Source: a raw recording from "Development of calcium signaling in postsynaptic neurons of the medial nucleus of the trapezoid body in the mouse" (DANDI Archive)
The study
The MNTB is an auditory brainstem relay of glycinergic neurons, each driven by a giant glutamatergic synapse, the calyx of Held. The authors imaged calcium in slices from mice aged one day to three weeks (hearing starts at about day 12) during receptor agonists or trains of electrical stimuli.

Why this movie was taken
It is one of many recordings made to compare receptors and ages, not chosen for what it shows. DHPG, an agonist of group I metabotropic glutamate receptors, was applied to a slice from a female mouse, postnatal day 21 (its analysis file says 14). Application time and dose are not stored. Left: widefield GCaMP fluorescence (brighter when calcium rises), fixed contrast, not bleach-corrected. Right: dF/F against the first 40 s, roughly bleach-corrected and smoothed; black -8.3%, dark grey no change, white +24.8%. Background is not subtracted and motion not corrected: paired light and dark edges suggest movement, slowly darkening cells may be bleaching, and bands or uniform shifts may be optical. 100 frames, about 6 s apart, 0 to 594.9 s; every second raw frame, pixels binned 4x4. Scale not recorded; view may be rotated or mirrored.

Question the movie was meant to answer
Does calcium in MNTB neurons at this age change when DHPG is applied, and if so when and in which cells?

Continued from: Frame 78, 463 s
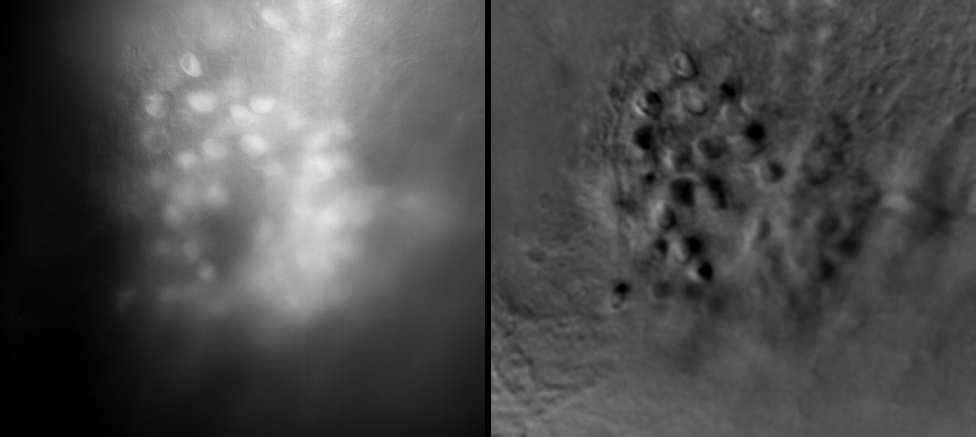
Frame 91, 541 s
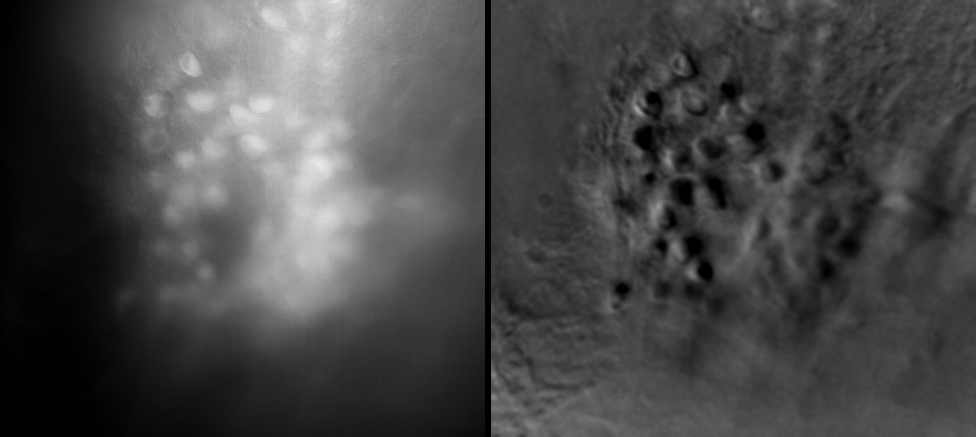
The upper-cluster neuron partly recovers from its calcium rise. Its excess falls from 463 s to about 500 s and then levels off through 541 s, leaving a little over half of the peak increase. A decline over tens of seconds in one cell, with neighbours unchanged, fits calcium being cleared back toward a still raised level, and is hard to explain by a focus change that stayed put.

The late structure opposite the outlying cell stays level through this interval, at about half of its peak rise. Sustained calcium entry could hold it there, though a lasting refocus could account for the part that remains.

At 541 s the whole field dims together by about 1%, across cells and cell-poor tissue alike, so the illumination probably changed. The other principal neurons keep their dark bodies and paired edges as the slice goes on drifting slowly sideways. The first responders stay low, so nothing suggests a second response to DHPG.

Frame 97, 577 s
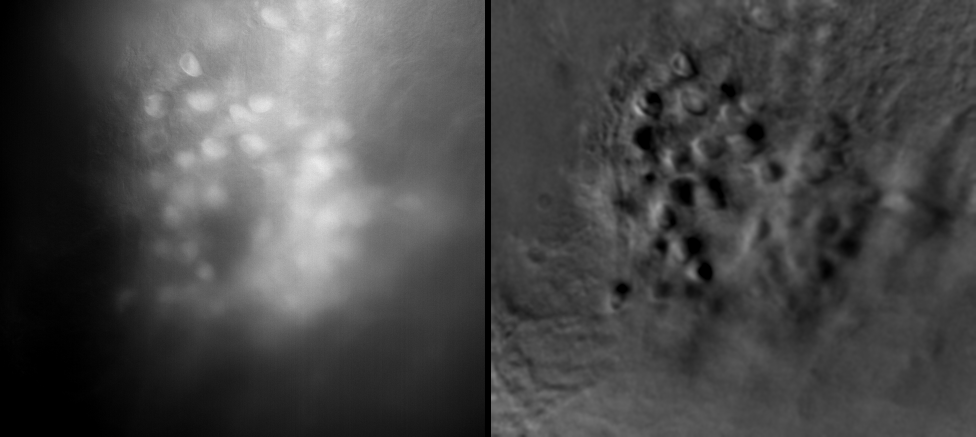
A second sharply focused principal neuron, in the upper-middle cluster, probably begins a calcium rise. Its body starts to brighten at about 553 s, is clearly paler by 565 to 571 s and is lightest at 577 s, when its raw fluorescence is also brighter. The change fills most of the body in place and brings no new dark edge, while neighbouring neurons keep their dark bodies and paired edges. By 577 s it amounts to nearly 3% of the cell's fluorescence. A field-wide light change or slice shift should have altered the neighbours too, so a local refocus is an unlikely explanation.

Because it is a single cell, hundreds of seconds after the first structures faded, this looks more like spontaneous activity, with spikes opening calcium channels or a local store release, than a shared DHPG response; that is a guess.

The late structure opposite the outlying cell is unchanged beside its dark neighbour, and the first responders stay low.

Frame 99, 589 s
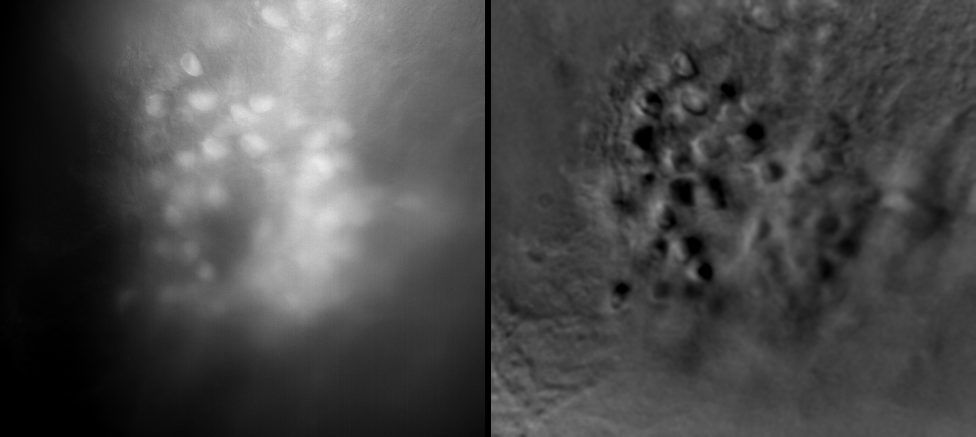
The upper-middle principal neuron reaches the top of its calcium rise. It brightens a little more to 583 s, while the whole field dims, and then holds or slips slightly by 589 s. Climbing for about 30 s and levelling off, in one cell only, supports a calcium rise and not a refocus. The upper-cluster neuron beyond it brightens slightly again over the same seconds, which may be a second, smaller rise, but the slice also slides partway back sideways between 583 and 589 s, so movement could contribute there.

The dimming at 583 s spans cells and cell-poor tissue and mostly reverses, so it fits fluctuating light and not calcium removal. Most neurons keep dark bodies and paired edges, and the late structure opposite the outlying cell stays level.

With the recording nearly over, the MNTB neurons have shown no shared somatic response. The best candidate for a DHPG effect remains the transient rise in structures beside and between them, from about 150 to 300 s, although its timing cannot be matched to application.

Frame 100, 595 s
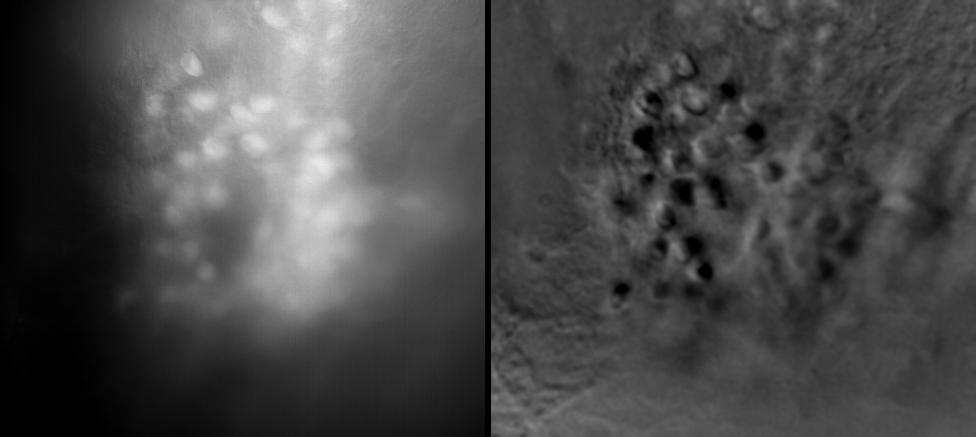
The MNTB neurons and the structures around them show no distinct new calcium change in the last 6 s. The sharply focused principal neurons keep their dark bodies and paired edges, and the late structure opposite the outlying cell stays at about half of its peak rise.

The upper-middle neuron remains raised, perhaps just past its peak, so its calcium rise is probable but its recovery lies beyond the recording.

For the question asked, this movie shows no shared somatic calcium response in the focused neurons. In other work MNTB neurons carry group I mGluRs that still raise their excitability in adulthood (PMC7674593), so the receptors are probably present. Their coupling to calcium stores may be weak at this age, or DHPG may have been too dilute, or its effect hidden by bleaching, out-of-focus light and the focus change of 126 to 204 s. The transient rise in structures beside and between these neurons, from about 150 to 300 s, remains the best candidate effect, but its link to DHPG is unproven.

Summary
MNTB principal neurons normally convert glutamate from the calyx of Held into precisely timed glycinergic inhibition. DHPG bypasses that fast synapse: in other neurons, group I mGluRs act through Gq and IP3 to release stored calcium. Here, the sharply focused principal neurons showed no shared whole-body calcium rise from 0 to 595 s. Many slowly darkened instead, probably through bleaching, with a focus change between 126 and 204 s and slow sideways drift after about 300 s.

Structures beside the nucleus and between its upper neurons behaved differently. An isolated, roughly cell-sized one and several blurred patches brightened from about 145 to 150 s, plateaued to about 250 s and kept a third to a half of their rise at 300 s. The slice was back at its starting place sideways during the plateau, so a calcium response is likely, but the cells are unidentified. A diffuse rise in dim tissue came on between 126 and 132 s, held, and collapsed from about 246 s, leading the patches both ways. It probably marks a bath or optical change. The dips at 252 (in part), 306 and 457 s were illumination flicker.

Later, single cells rose alone: a structure opposite the outlying cell (about 312 to 367 s), an upper principal neuron (from about 405 s) and an upper-middle one (from about 553 s). The first two partly recovered.

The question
The movie answers the question partly. It shows no shared somatic calcium rise in the focused MNTB neurons: they stay dark or edge-outlined at 144, 264, 451 and 595 s. Two of them probably had isolated late rises, visible at 451 and 583 s, which look more spontaneous than drug-evoked.

The best candidate response lies in the structures beside and between them, from about 150 to 300 s; they are bright at 204 to 246 s and faint or gone at 451 s. The timing is plausible: in an AMPA recording from the same mouse, and in a DHPG recording at postnatal day 14, calcium rises also began at about 140 to 165 s. Without the application time or a vehicle control, I still cannot attribute it to DHPG. Bleaching, refocusing during the expected response and out-of-focus light could hide small somatic responses, and the uncertain age (21 or 14 days) limits any developmental conclusion.

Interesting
1. Structures beside and between the focused neurons rose and recovered while those neurons did not. They could be glia, processes or deeper neurons with stronger mGluR signalling; astrocytes do wrap MNTB neurons (PMC5979592). I am fairly sure of the calcium change, but not of cell identity or cause. Timed DHPG, mGluR1/5 blockers, vehicle controls and cell-type markers would test this.

2. Two focused principal neurons brightened alone, by about 3%, long after the first response faded. I am fairly confident these are calcium rises, because no neighbour changed, but not of their cause. In other work, group I mGluRs raise MNTB excitability (PMC7674593), so delayed spiking is possible as well as spontaneous activity. Drug-free recordings and spike blockade would separate these.

3. The diffuse rise lasted just under two minutes and led the patches by about 20 to 40 s. It was not equal over the field, and two other DHPG recordings at postnatal day 21 showed nothing comparable in size, so it is not an inevitable effect of applying the drug. It may mark solution exchange or weak calcium in blurred tissue; my confidence in either is low. Imaging a vehicle or inert dye pulse would test it.

